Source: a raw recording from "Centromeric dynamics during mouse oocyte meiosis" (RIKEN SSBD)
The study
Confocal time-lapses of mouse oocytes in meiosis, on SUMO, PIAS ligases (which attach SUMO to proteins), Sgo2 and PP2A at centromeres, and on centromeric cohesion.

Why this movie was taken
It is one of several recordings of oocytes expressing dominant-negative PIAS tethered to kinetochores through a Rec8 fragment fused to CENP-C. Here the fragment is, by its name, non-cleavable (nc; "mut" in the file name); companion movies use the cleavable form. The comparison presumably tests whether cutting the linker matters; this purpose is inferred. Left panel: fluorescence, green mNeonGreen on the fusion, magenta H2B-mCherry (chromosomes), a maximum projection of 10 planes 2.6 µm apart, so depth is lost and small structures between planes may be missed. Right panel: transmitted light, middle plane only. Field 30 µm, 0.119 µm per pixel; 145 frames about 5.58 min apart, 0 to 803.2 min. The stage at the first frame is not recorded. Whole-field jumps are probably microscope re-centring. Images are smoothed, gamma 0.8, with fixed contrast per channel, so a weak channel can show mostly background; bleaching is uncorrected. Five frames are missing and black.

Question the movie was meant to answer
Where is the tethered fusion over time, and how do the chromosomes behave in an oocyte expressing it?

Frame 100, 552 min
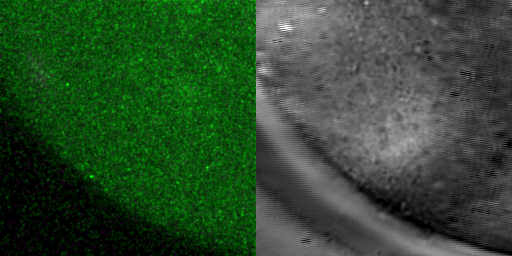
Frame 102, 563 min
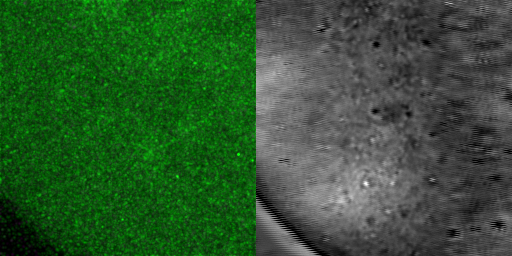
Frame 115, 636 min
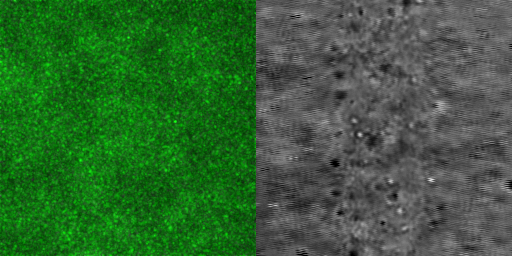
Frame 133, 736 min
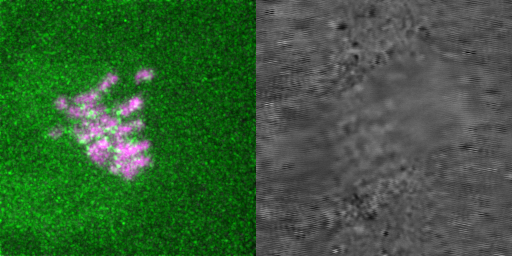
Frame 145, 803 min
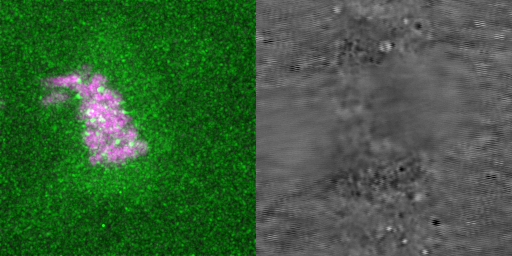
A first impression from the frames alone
Stray chromatin bodies lie on opposite sides of the plate at the same time, from earlier than the notes state. Seen in the frames: at 753 and 775 min one compact H2B-mCherry body lies off one face of the plate and a smaller, dimmer one off the other face. A faint small body is already on that second side at 736 min, so this side did not begin to shed chromatin only at 764-770 min. Both bodies are about 1.5-2 µm across, well below the longest rods (about 6 µm). Established: if sister cohesion fails before anaphase, single chromatids can drift toward opposite poles. Inference: the pair could be prematurely separated sisters, which would be a direct phenotype of disturbed centromeric protection. They could equally be two unrelated misaligned dyads, or rods seen end-on. Identity between 736, 753 and 775 min is not proven on the second side.

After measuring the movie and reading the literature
Stray chromosome pieces beside the second-division plate
Late in a recording of one mouse egg cell, up to three small chromosome pieces at a time lie off the two sides of the main group; they may be single halves of chromosomes that came apart too early, but intact small chromosomes are not ruled out and nothing shows that opposite pieces were once partners.

The tests that would settle this, raw z-stacks, spreads and untreated oocytes, are not available, and one substitute came out unhelpful, so identity and cause stay open.

What is seen, in one oocyte: from 698 min small chromatin bodies lie off the plate, on both faces in 8 of 20 readable frames. They are well above noise. The first reader was right that the left side had a body by 736 min; it had one at 698 min. At 775 min, however, the left body is joined to the plate and then forms the tip of a strand. Nor is there one pair: three bodies are out in 3 of 20 frames, and two on the right with none on the left in 2. Both sides are occupied as often as independence predicts (8 against 7.65). Bodies on the right move out to 11.6 µm and then lie closer; none is separate at the end, but identity between frames is unproven.

What they are is inferred. All five companions pass anaphase I at about 390-540 min, so meiosis II is likely here, though this first division was not filmed. Strays hold a median 2.4% of projected H2B, half a mean dyad; 17 of 30 detections (repeated views of a few bodies) fall below 2.5%. The ruler reads 5.3-5.7% for isolated bivalents that should read 5%, and only 2 of 490 read under half of 5%. Three bodies of 1.8-2.4% at once are too many small dyads. This favours single chromatids (about 60%).

Against it: in absolute units companion strays are 0.37-0.46 of a bivalent, between chromatid (0.25) and dyad (0.5); 13 of 30 detections here reach 2.5% or more; the right body at 787 min is two-lobed at 4.3%. Foci and widths do not decide.

Could the projection produce this? Not the bodies. But planes 2.6 µm apart can under-count small ones, overlap in the plate inflates every stray's percentage, depth is lost for 'opposite sides', and gamma and smoothing were only approximately undone.

Similar strays occur in 4 of 5 companions, with both fusion versions; L30 keeps an orderly plate. With no untreated oocyte, PIAS as cause is untested.

The nearest paper opened, PMC9858517, already films scattering, realignment and opposite-side repositioning of single chromatids after Rec8 loss. The probable source, Ding et al. 2018, was not readable; PMC12436617 says it shows SUMO and PIAS maintain pericentromeric cohesin. What is left is another probable instance of a known phenotype.

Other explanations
1. Misaligned intact dyads (about 35% as the main account; likely for at least some right-hand detections). For: companion content in absolute units, frame 142, the 13 of 30 detections at or above 2.5%. Against: several bodies below 2.5% at once, 2 of 490 calibration rate.

2. One pair of sisters pulled to opposite poles (about 5% for any given pair). For: opposite faces, sometimes similar content. Against: three bodies in 3 of 20 frames, no excess of coincidence, no separation event seen.

3. Chromatin attached to the plate: true of the left body at 775 min; at 736-753 min it is separate in projection, but a faint link between planes cannot be excluded.

4. Noise or display artefact of the bodies' existence (<2%): high signal, 0 inverted detections, at most 0.4% saturated pixels. Projection can alter their content and apparent separation.

5. Meiosis I univalents or bivalents (about 10%, a question of stage that overlaps the others): companion timing and small content argue against.

6. Misalignment from injection, imaging or light as the cause: not excluded; no untreated control. L30 aligns well under similar imaging, one oocyte.

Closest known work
Nearest opened: PMC9858517 (passages). Partial Rec8 degradation in live metaphase II mouse eggs with H2B-mRFP; single chromatids scatter, about 62% of misaligned ones realign within 3 h in controls, and separated chromatids are often repositioned to opposite sides of the equator. Same: small bodies off both faces, some returning. Different: cohesin removed directly, single-chromatid identity established. Left as new here: only that similar strays occur with tethered dominant-negative PIAS, which the source study probably already covers.

PMC12436617 (passages): single sisters in metaphase II when separase is not re-inhibited; cites Ding 2018. Different trigger, spreads.

PMC5612927 (passages): Mps1 inhibition gives single sisters after meiosis I. Different trigger.

PMC5454377 (abstract opening only): age-related premature sister separation.

Ding et al. 2018: not opened.

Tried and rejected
Sister-pair reading: coincidence and counts give no support. Absolute H2B against the same movie's bivalents: intermediate between chromatid and dyad, does not support the chromatid reading. Dyad reference in meiosis II of L30: only 3 detections at about 8-9.4% and 1.4-1.6 µm wide, probably plate clumps or merged dyads; a repeat gave 4 (median 8.4%) and none late, so not usable as a ruler. Anaphase I dyad reference: few, and the rest partly out of field. Opening-based widths of plate protrusions did not discriminate (0.86-1.19 µm medians in all movies); hand profiles: three on plate rods and strand 1.2-1.3 µm, strays 0.9-1.2 µm, so the widest stray equals a plate rod. Focus counts unreliable: 1.07 per stray against 0.39 in the ring control. No claim on cleavable against non-cleavable: too few oocytes. Searches for the source failed.

